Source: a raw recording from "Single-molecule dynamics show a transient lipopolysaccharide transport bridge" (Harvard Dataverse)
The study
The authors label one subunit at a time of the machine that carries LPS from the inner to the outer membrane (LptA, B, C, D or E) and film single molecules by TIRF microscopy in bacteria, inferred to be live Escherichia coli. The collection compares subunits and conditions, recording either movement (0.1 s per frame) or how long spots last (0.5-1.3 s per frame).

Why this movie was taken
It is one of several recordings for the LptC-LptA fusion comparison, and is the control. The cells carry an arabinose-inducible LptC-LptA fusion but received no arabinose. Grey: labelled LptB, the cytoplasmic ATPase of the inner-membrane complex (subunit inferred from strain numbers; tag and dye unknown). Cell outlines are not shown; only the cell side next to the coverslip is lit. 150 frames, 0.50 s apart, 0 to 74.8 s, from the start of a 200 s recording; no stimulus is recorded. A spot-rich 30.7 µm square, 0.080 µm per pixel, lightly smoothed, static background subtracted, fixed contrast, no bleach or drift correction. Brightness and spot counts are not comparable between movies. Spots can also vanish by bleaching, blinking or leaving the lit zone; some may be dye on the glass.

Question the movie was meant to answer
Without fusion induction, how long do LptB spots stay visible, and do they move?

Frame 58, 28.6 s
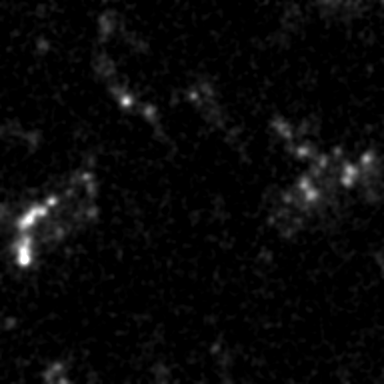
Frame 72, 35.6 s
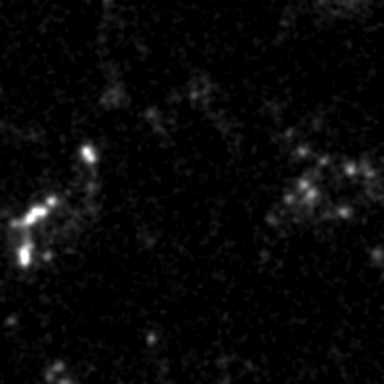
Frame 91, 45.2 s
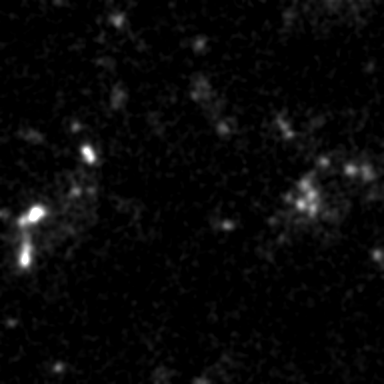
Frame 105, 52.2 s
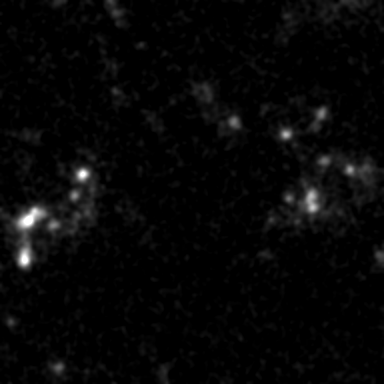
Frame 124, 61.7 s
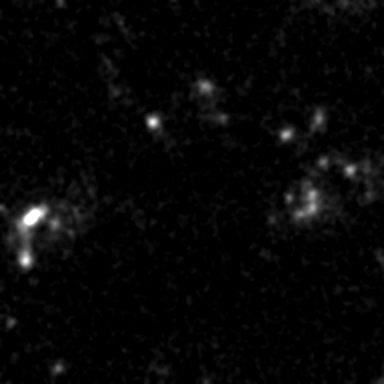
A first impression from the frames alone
One LptB stop site is used on at least four separate occasions over about 44 s. Seen: compact LptB spots sit within about 0.25 µm of the same place at 27.6, 31.6, 52.2 and 70.3-71.3 s, with other views in between in which the site is dark. Nearby places also repeat. The two sites of the bright pair (35-47 s) lie close to spots seen at 0.0 s and 14.6 s, and one is reoccupied at 70.3 s. A further site is lit at 8.5 and 45.2 s. Inference: capture may happen at a few fixed places, such as standing LptD-LptE or LptA-loaded docking points in the outer membrane, visited by successive inner-membrane complexes. A single blinking dye is less natural, because the spots differ in brightness and the 51-54 s visitor creeps away from the site. Chance overlap in a small, busy contact area is still possible. My notes treated recurrences as isolated cases and did not recognise this cluster.

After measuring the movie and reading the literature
Repeated LptB visits, but no single docking point
Labelled LptB spots lit the same quarter-micrometre neighbourhood of one patch four times with dark gaps, but one of the four only passed through and three such visits are not beyond chance, so a fixed docking point is not shown; whether the returns are new molecules or one blinking dye could not be tested.

What could not be tested comes first: no fixed-cell blinking control, no second colour for LptD/E, and 75 of 200 s. Whether a return is a new molecule or the old one is untested.

LptB belongs to the inner-membrane half of the LPS transporter. If outer-membrane partners stood still, successive complexes might pause at one place. The first reader saw four pauses near one point.

All four bright episodes are real: the trace rises at about 27.5, 31.5, 52 and 70-71 s and falls between. They are not four stops. The 51-53.5 s molecule travels 0.77 µm through the neighbourhood. The 27.5 s spot moves while visible. The 31.5 and 70 s stops differ by 0.18 µm, against about 0.02-0.03 µm repeatability for a bright fixed pair and up to 0.1 µm drift. At most three of four are compact stops, and three within 0.25 µm has p = 0.13-0.21. None of 80 bright stops in the movie reaches four strict visits. 7.7% of distant footprint pixels also have four or more episodes.

Measurements against my reading: within this patch, 10 visit pairs lie within 0.10 µm against 1.7-4.8 expected (p <0.001 to 0.032), seven of them at the bright-pair end; the rest is weaker (p 0.04-0.21). With dark gaps required, 3 of 3 other uninduced movies show excess at jitter of 0.24 µm or more; the main movie (7 against 3.8-12.9) and 2 of 2 induced movies do not, the latter on few spots. At 0.16 µm jitter the 0.25 µm excess is no longer significant anywhere.

Returns have shorter dark gaps than neighbouring pairs (16.5 against 23.5 s) and slightly closer brightness, as expected if some are the same molecule. Most gaps still exceed 6 s, and pairs are not independent. Single dyes can blink for seconds and fake clusters (PMC7536177).

The raw data can add overlaps: the crop was chosen for many spots, TIRF flattens a curved cell, frames are 0.5 s, and bright spots are clipped.

The nearest paper opened is PMC5852019: bridged Tol-Pal adopts outer-membrane islands. TonB is confined on the 0.2-0.3 µm scale (PMC5147803). Extending this to LptB is inference. The source paper could not be opened; the record says nothing on reuse.

Verdict: a recurrently lit neighbourhood, yes; one docking point used four times, no. Mobile molecules and chance overlap in a crowded patch, perhaps with some re-lit dyes, is about 65% likely.

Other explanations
1) One blinking or re-entering molecule as the main cause at the site, about 12%. For: 27.5 and 31.5 s agree to 0.09 µm, amplitudes 106 and 139; pooled gaps are shorter than for neighbours. Against: the 51-53.5 s visitor is brighter (peak near 230-250 grey levels; the fitted 334 is beyond the 255 display limit) and mobile; in the main movie amplitude match is no better than for neighbours (0.24 vs 0.23).
2) Fixed LptDE or LptA-loaded point reused by successive complexes, about 6%. For: close returns in the footprint and in 3 other uninduced movies. Against: scatter, the transit, p = 0.13-0.21 at the site, no excess in the whole main movie.
3) Confinement zone or outer-membrane island of about 0.2-0.3 µm, about 12%. For: fits the scatter, and excess fades when jitter is as small as 0.16 µm; known for other bridged proteins. Against: cell shape and uneven illumination produce the same fading.
4) Drift, noise or display processing alone, about 3%. Against: drift at most about 0.1 µm, dark off-cell trace.

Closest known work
Nearest that I opened: PMC5852019 (passages). Colicin E9 bridging gives inner-membrane Tol-Pal proteins the restricted mobility and clusters of outer-membrane islands. Same: a trans-envelope link sets where an inner-membrane protein stops. Differs: Tol-Pal, not Lpt; the passages read do not report successive visits to one point. Left as new: only successive LptB visits to one point, which is not established here.
PMC5147803 (passages): TonB and FepA confined to radii of about 0.27 and 0.18 µm; TonB slowed by ligand-loaded FepA. Same scale as the scatter; no site reuse in the passages read.
PMC7536177 (passages): single dyes, including PA-JF549, detected on average more than four times with seconds-scale blinking, giving apparent clusters. Can mimic reuse; differs in being PALM on immobile molecules, and the dye here is unknown.
PMC11898776 (passages): bulk LPS transport in E. coli; cites the source paper for bridge detection. No LptB visits in the passages read.
PMC13742822 (opened, 1,786 characters, no match): LptB2FGC-LptH structures.
PMC8727689 (not opened, abstract): LPS-dependent Lpt complex stability.
PMC10842706 (source): not readable.

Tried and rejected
- Raw reuse count in the footprint (35 pairs vs 3.5-5.1): rejected; a persistent dim emitter at (90.3,185.6) flickered across threshold until about 40 s.
- Loose whole-movie count (58 vs 1.1 in the main movie): rejected; interrupted tracks of one emitter count as visits.
- A single wide 0.48 µm jitter as the null: found too lenient because positions can leave narrow cells; repeated at 0.16-0.32 µm. The smallest jitters are in turn too strict, since they keep the clustering being tested.
- 'Artefact' as the verdict: dropped, because blinking was never tested directly.
- 'Recurs as one dye would' for the bright pair: one case only; a fixed site would look the same.
- Drift as the cause: rejected.
- Same-frame loss of the bright pair at about 47.5 s: noted, one event, not pursued.
Processing: static projections were not used to detect events, but TIRF is a 2D projection of a curved cell, 0.5 s frames blur fast motion, the crop was chosen for many spots, and display smoothing, 2x enlargement and clipping limit positions and amplitudes. Crop selection and projection could raise apparent overlaps; only 75 of 200 s is available.

